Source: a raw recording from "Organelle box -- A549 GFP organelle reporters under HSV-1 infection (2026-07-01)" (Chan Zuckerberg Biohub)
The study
The archive films live A549 human lung adenocarcinoma cells, each well carrying one GFP-tagged organelle marker, either uninfected or given mCherry-tagged herpes simplex virus 1 (HSV-1) at MOI 3, on a spinning-disk confocal.

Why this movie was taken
It is one of 16 fields of the infected well for this marker; 9 fields of well A3 are the uninfected control. Nobody chose it for what it shows, and fields of one well may overlap and are not independent replicates. Four panels show one field: top left, GFP-tagged SLC3A2 (plasma membrane marker), a maximum projection that may not span the whole cell depth; top right, label-free phase, one plane; bottom left, the virus's mCherry, which fills infected cells, one plane; bottom right, Hoechst (DNA), one plane. Seven frames, at 0, 3, 6, 9, 12, 15 and 18 h after virus was added; 0.351 µm per pixel. Cells can move, divide or detach unseen between frames. Fluorescence is reduced in size and shown with gamma 0.7 at fixed contrast; the brightest parts can saturate. No correction for bleaching, drift or focus was made.

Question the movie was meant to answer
Do the plasma membrane marker, cell shape, nuclei and viral mCherry signal change over 18 h after virus is added, and if so when and in which cells?

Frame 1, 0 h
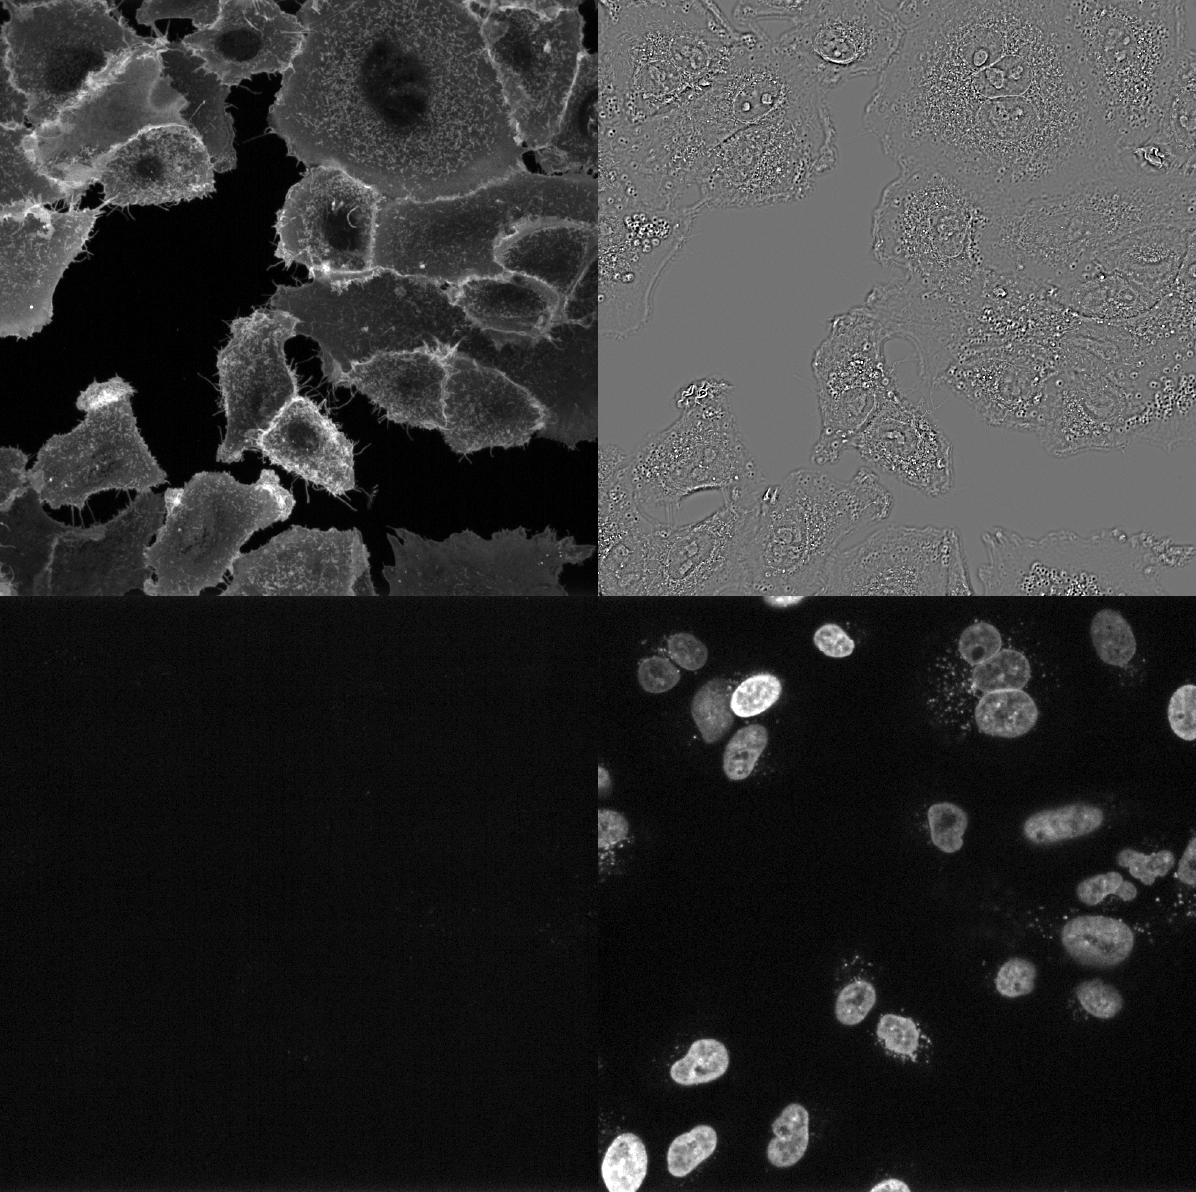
These are A549 lung carcinoma cells, adherent epithelial cells that spread on the substrate and join in loose islands. Their surface carries SLC3A2 (CD98 heavy chain), which escorts amino acid transporters such as LAT1 to the plasma membrane and binds β1 integrins, so the GFP tag outlines each cell's surface. In other work, HSV-1 fuses with the host membrane and sends its capsid to a nuclear pore. Viral genes are then expressed and the genome is copied inside the nucleus, often pushing host chromatin aside, while the cytoskeleton and membrane traffic are rearranged. The experiment asks when, and in which cells, these steps alter surface, shape and nuclei; mCherry reports viral gene expression, not entry itself.

At 0 h no cell shows mCherry above background, as expected before viral genes have been expressed, so this is the baseline. The cells are flat and well spread, with SLC3A2 along cell contacts, in fine surface speckles, and in filopodia or retraction fibres at free edges; the brightest patches are probably ruffled or folded membrane. Marker level already differs among cells. Most nuclei are smooth ovals with textured chromatin, but a few are lobed, and one giant cell holds three clustered nuclei. These irregularities predate any viral effect. Hoechst specks beside some nuclei may be dye trapped in vesicles.

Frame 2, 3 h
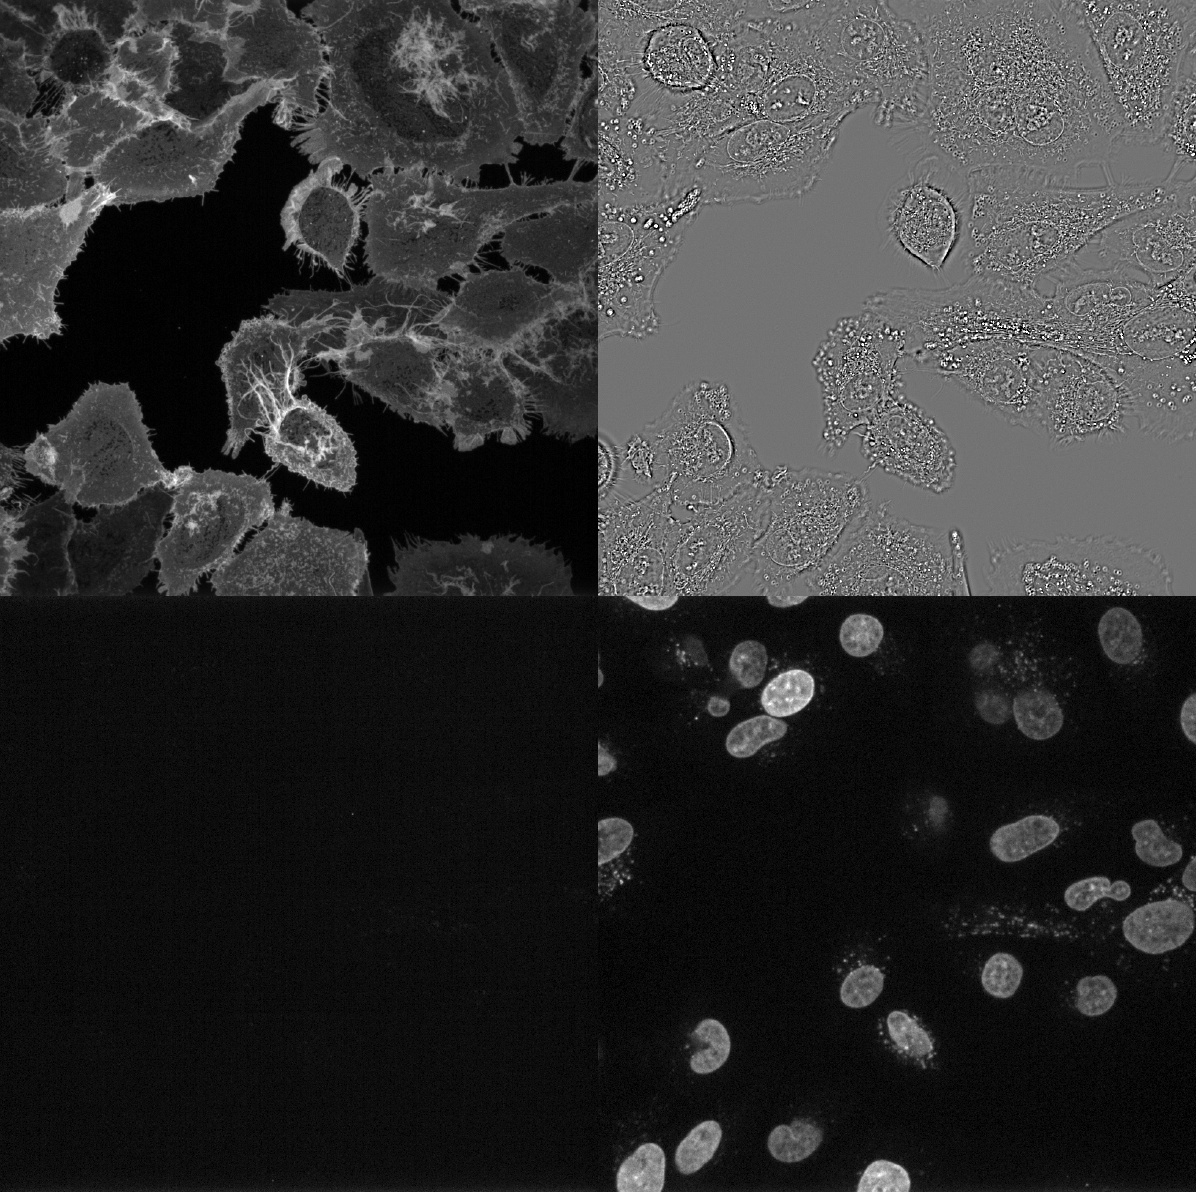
The cells are reorganising their surfaces and contacts before viral mCherry is detectable in any of them. SLC3A2 now outlines long, branching folds or microvillus-like protrusions over the giant cell and across the touching central pair, and many margins bristle more densely. Actin remodelling probably drives this. HSV-1 binding and entry can provoke such protrusions in other work, but uninfected fields of the same experiment carry similar branching folds at this time, so they are no sign of infection by themselves.

The cell below the giant cell has pulled away from its neighbours and rounded up, ringed by retraction fibres; a cell near the upper left edge has rounded too. Neither shows the condensed chromosomes that mark mitotic rounding in the uninfected fields. Their nuclei look faint probably because they rose out of the Hoechst plane, not because they lost DNA. Elsewhere chromatin remains textured, without clear viral remodelling, although some nuclei have changed shape and the giant cell's three have shifted apart. Cytoplasmic Hoechst specks now line up with granules in an elongated cell, supporting the trapped-dye idea.

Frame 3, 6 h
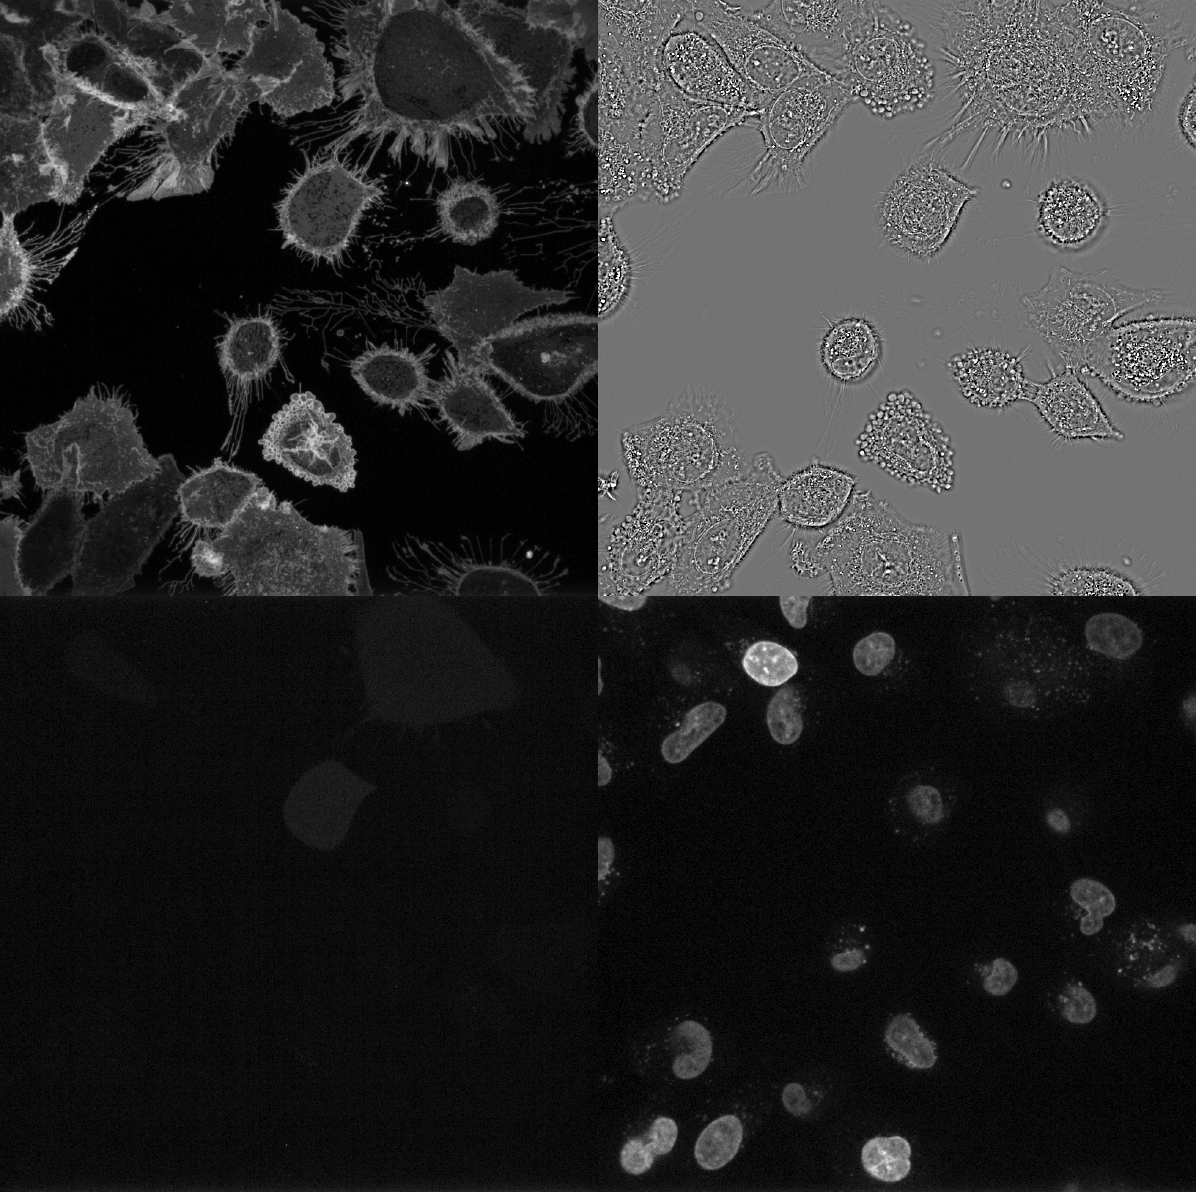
The infected cells are pulling in their edges and losing neighbours as viral gene expression becomes detectable. The area covered by cells has dropped by about a quarter since 3 h, while uninfected fields kept spreading, so the retreat belongs to the infected well. Faint mCherry now fills the giant cell, the cell below it and a contracted cell near the upper left, with a trace in a small round cell nearby and at the right edge. The first two rounders at 3 h are among these positive cells. The giant cell's flat neighbour, beyond an SLC3A2-lined border, is still a separate mCherry-negative cell.

Contraction has outpaced the reporter: several cells without clear mCherry are also rounded. Long SLC3A2-lined retraction fibres show that cell bodies withdrew while thin membrane tethers stayed attached; weakened adhesions and actomyosin tension probably drive this. SLC3A2 signal has also fallen per covered area, which uninfected fields show far less, although tall cells may exceed the projection. The brightest cell of the central pair is ringed by blebs, suggesting membrane detaching from its cortex; uninfected fields hold an occasional blebbing cell too, so the virus need not be the cause.

Smaller, fainter nuclear sections probably reflect focus and shape; viral chromatin remodelling is still not clear.

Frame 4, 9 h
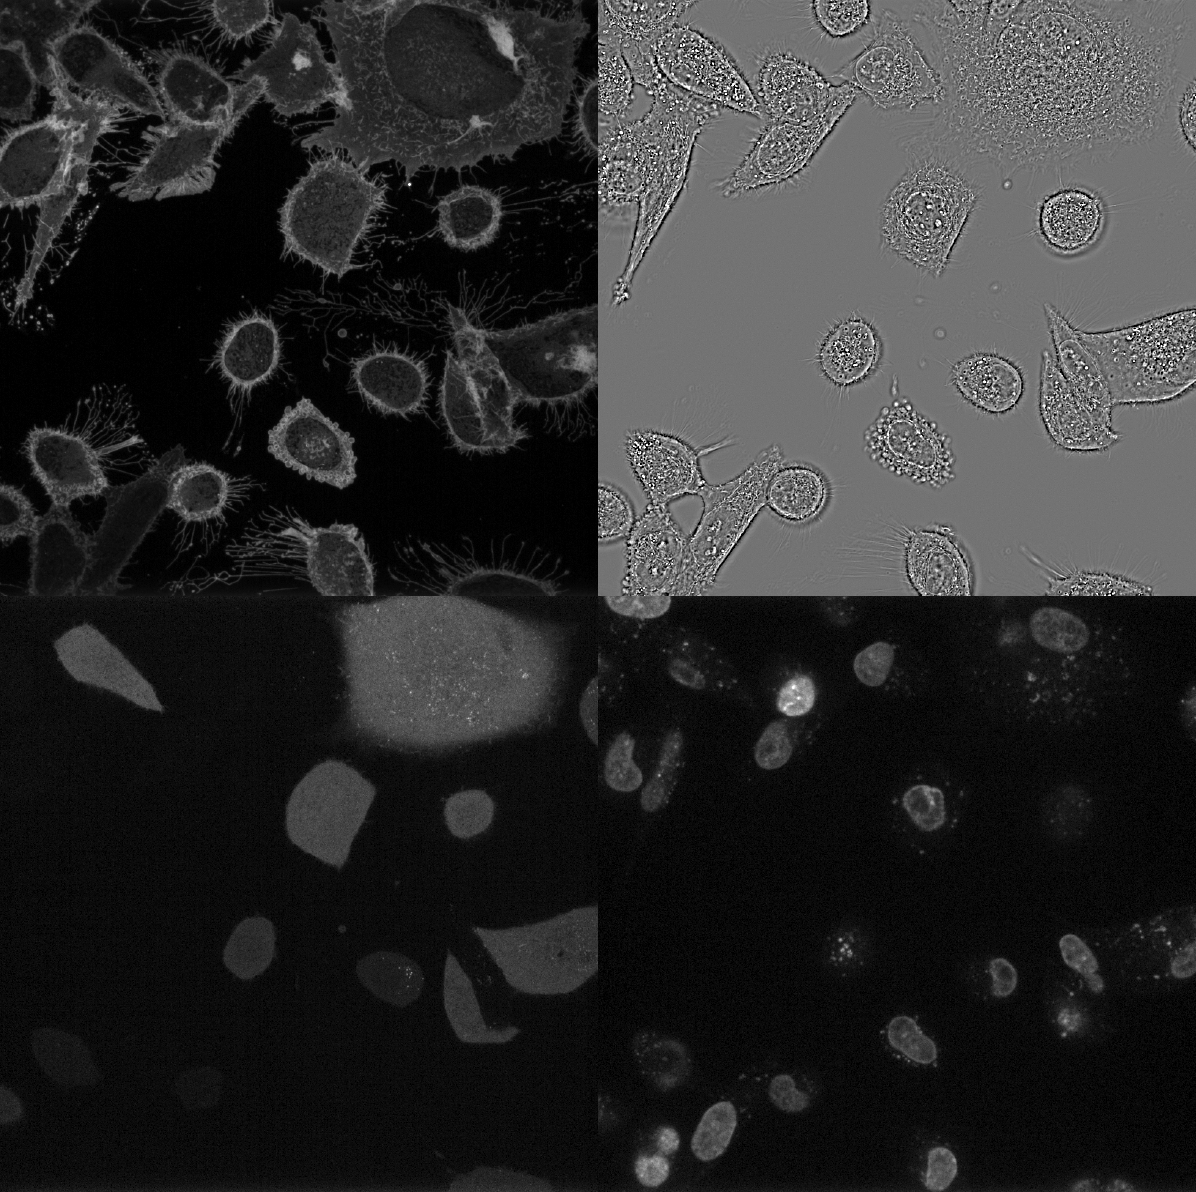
Viral gene expression has now taken hold in many cells, and the giant cell has probably fused with its neighbour. mCherry has brightened strongly in the cells first positive at 6 h and appeared in others, including rounded cells that lacked clear signal then; this supports contraction preceding the detectable reporter. The staggered onset probably reflects differences in viral dose, entry time and cell state; onset varying by over 3 h between cells is known for HSV-1 (PMC5671993).

The giant cell forms a broad SLC3A2-lined sheet over ground its mCherry-negative neighbour held at 6 h. The border between them is gone except for one bright fold, mCherry fills both territories, and the neighbour's nucleus has moved inside the giant cell's outline. Cell fusion explains this better than simple re-spreading; HSV-1 gB, gD and gH/gL suffice for it (PMC10892784). Overlap is not wholly excluded.

Smaller positive cells stay round. In the lower left, a formerly flat cell has contracted, with only faint mCherry; a contracted cell at the bottom has no clear signal. The blebbing cell remains mCherry-negative, arguing against rapid lysis. SLC3A2 signal keeps falling.

The nucleus below the giant cell has a brighter Hoechst rim on part of its edge, possibly early chromatin displacement, though focus could contribute.

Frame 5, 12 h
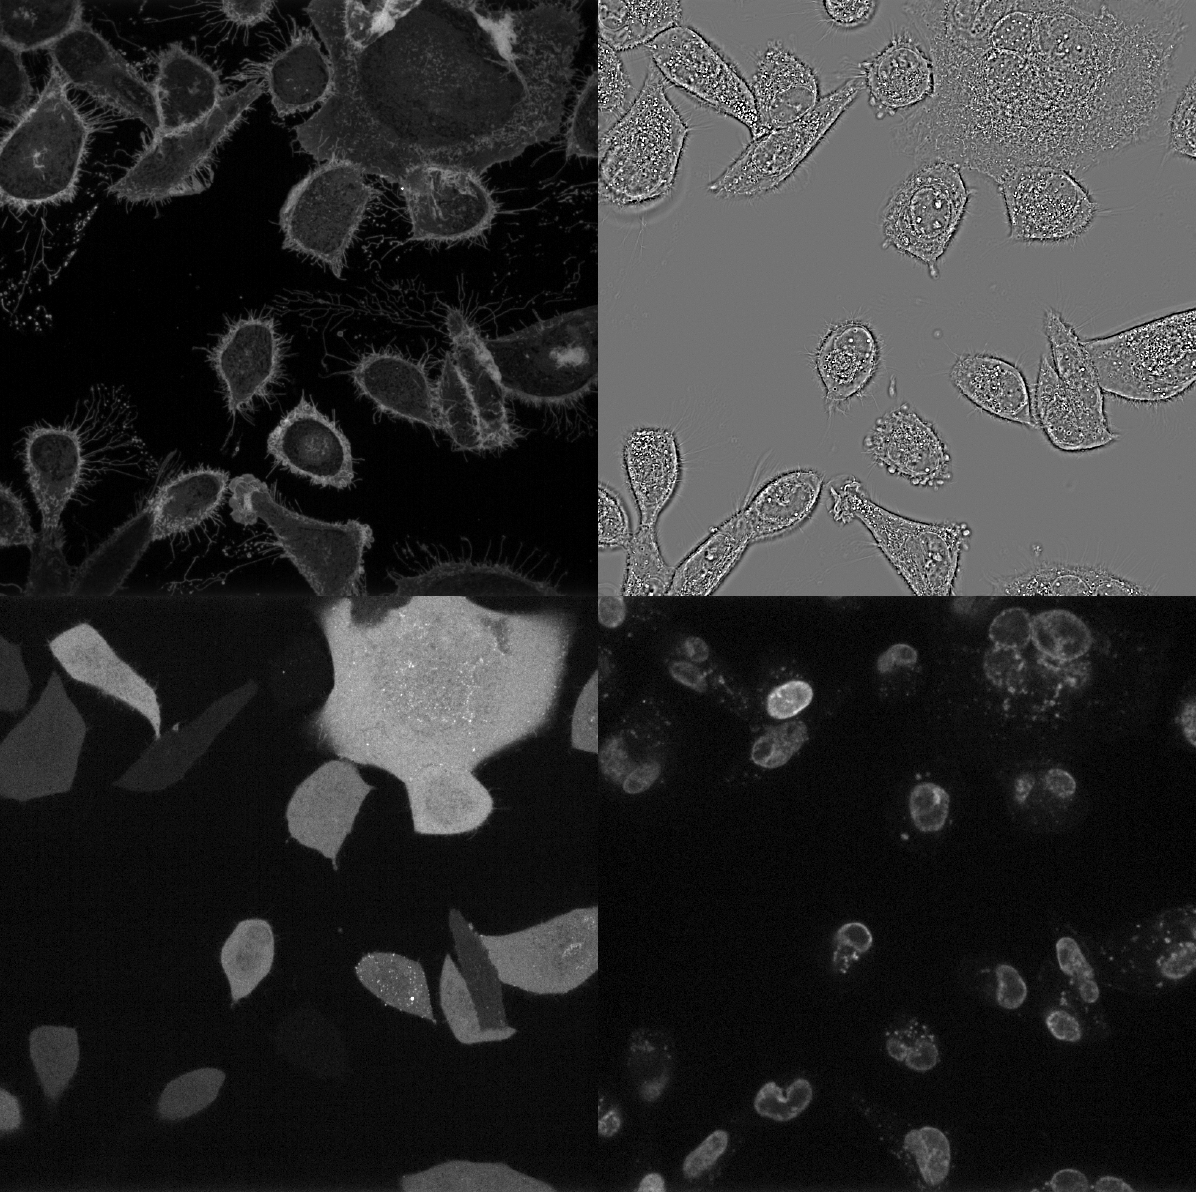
Infection is advancing: viral expression rises across most cells, and more cells appear to share cytoplasm. In the giant cell the nucleus that came from the neighbour now abuts the original cluster inside one mCherry-filled body, strengthening the case for fusion. At the left edge, two adjoining cells separated by an SLC3A2 border at 9 h now share one outline and even mCherry around two nuclei, another probable fusion. By contrast, the small rounded cell near the giant cell has re-spread against it with matching mCherry, but a bright SLC3A2 ridge still runs between them, so contact or overlap is likelier there.

Chromatin displacement is now easier to see. Several nuclei, including those in the giant cell, have Hoechst-bright rims and paler interiors, consistent with expanding replication compartments pushing host chromatin outward, as measured in other cells (PMC6832731), though focus varies.

Rounding is partly reversible: several positive cells have elongated and touched neighbours. The flat cell beside the giant cell has instead contracted, with barely detectable mCherry. The long-blebbing cell now has faint mCherry, so it was probably a late expresser rather than already dead. The bottom cell has re-spread with blebbed ends, still without clear mCherry.

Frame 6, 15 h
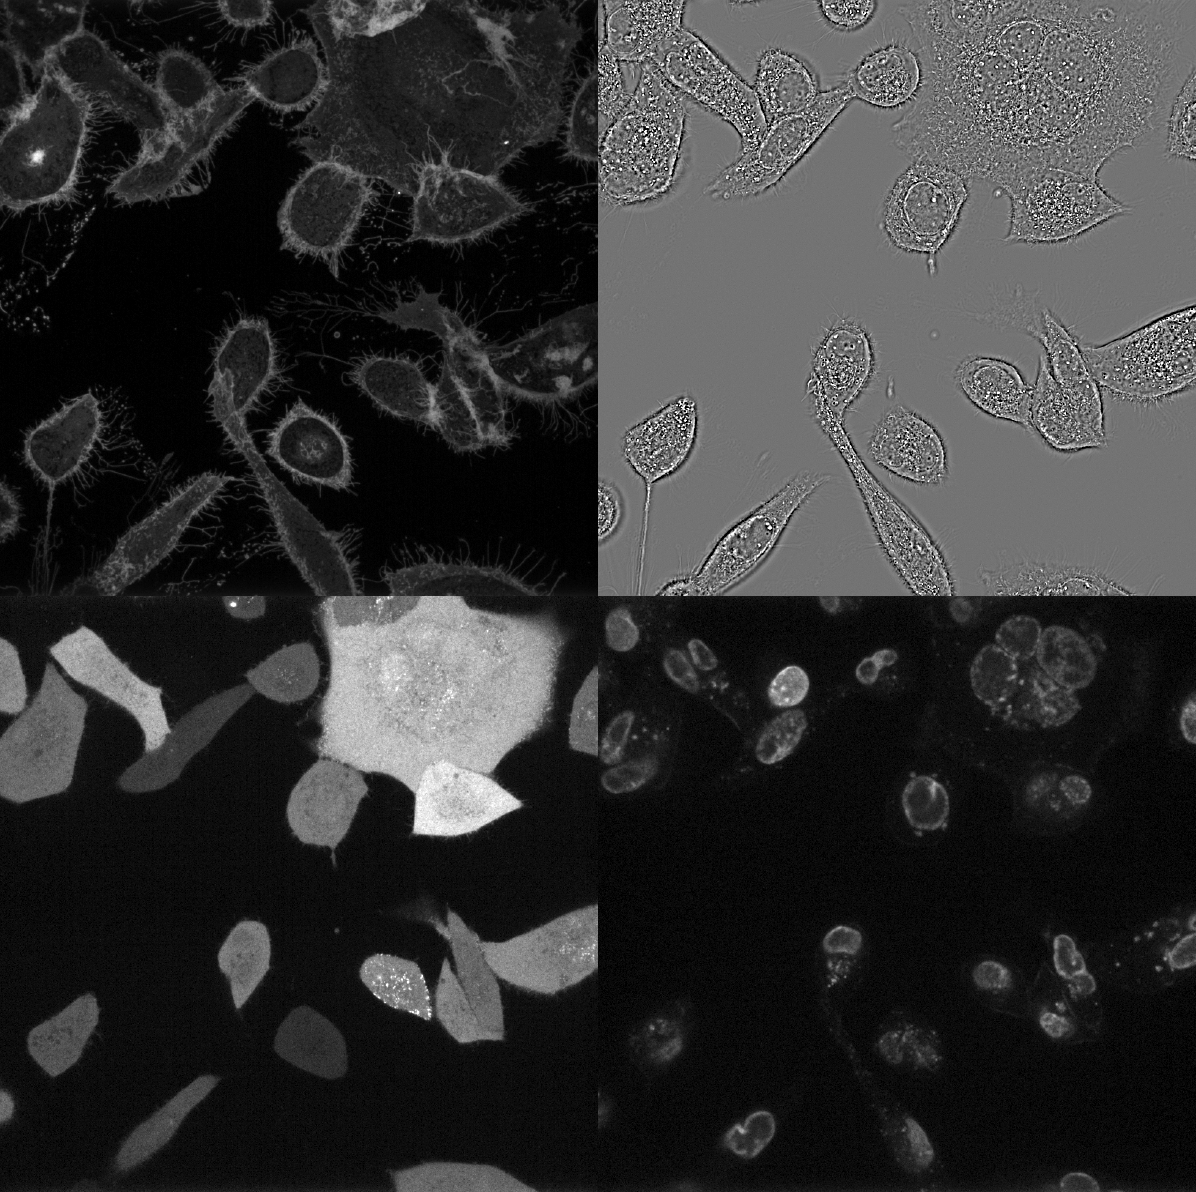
The infected cells are deepening their viral programme, and late expressers are catching up. mCherry is now clear in the contracted cell beside the giant cell, in the long-blebbing cell, whose blebs have mostly subsided while its nucleus looks granular and broken up, and in the once-dim member of the touching group. The small cell against the giant cell is now brighter than it, with a sharp mCherry step along their SLC3A2-lined border, so these two do not share cytoplasm. The two-nucleus cell at the left edge keeps one outline and even mCherry, and the giant cell keeps its neighbour's nucleus within its cluster, so fusion remains the best reading for both.

The rounded cell below the giant cell shows a nucleus about 40% larger in section than at 9 h, now with a rim brighter than its centre, fitting expanding replication compartments. By contrast, an mCherry-negative upper-left cell keeps bright, filled-looking chromatin in a nucleus that has not enlarged.

Negative cells still move: the bottom one has lost its end blebs and stretched to touch an infected cell. Concentrated SLC3A2 patches within some outlines may reflect internalised or Golgi-retained marker, though surface folds could project similarly. mCherry puncta have multiplied in one cell, perhaps through vesicular uptake or aggregation.

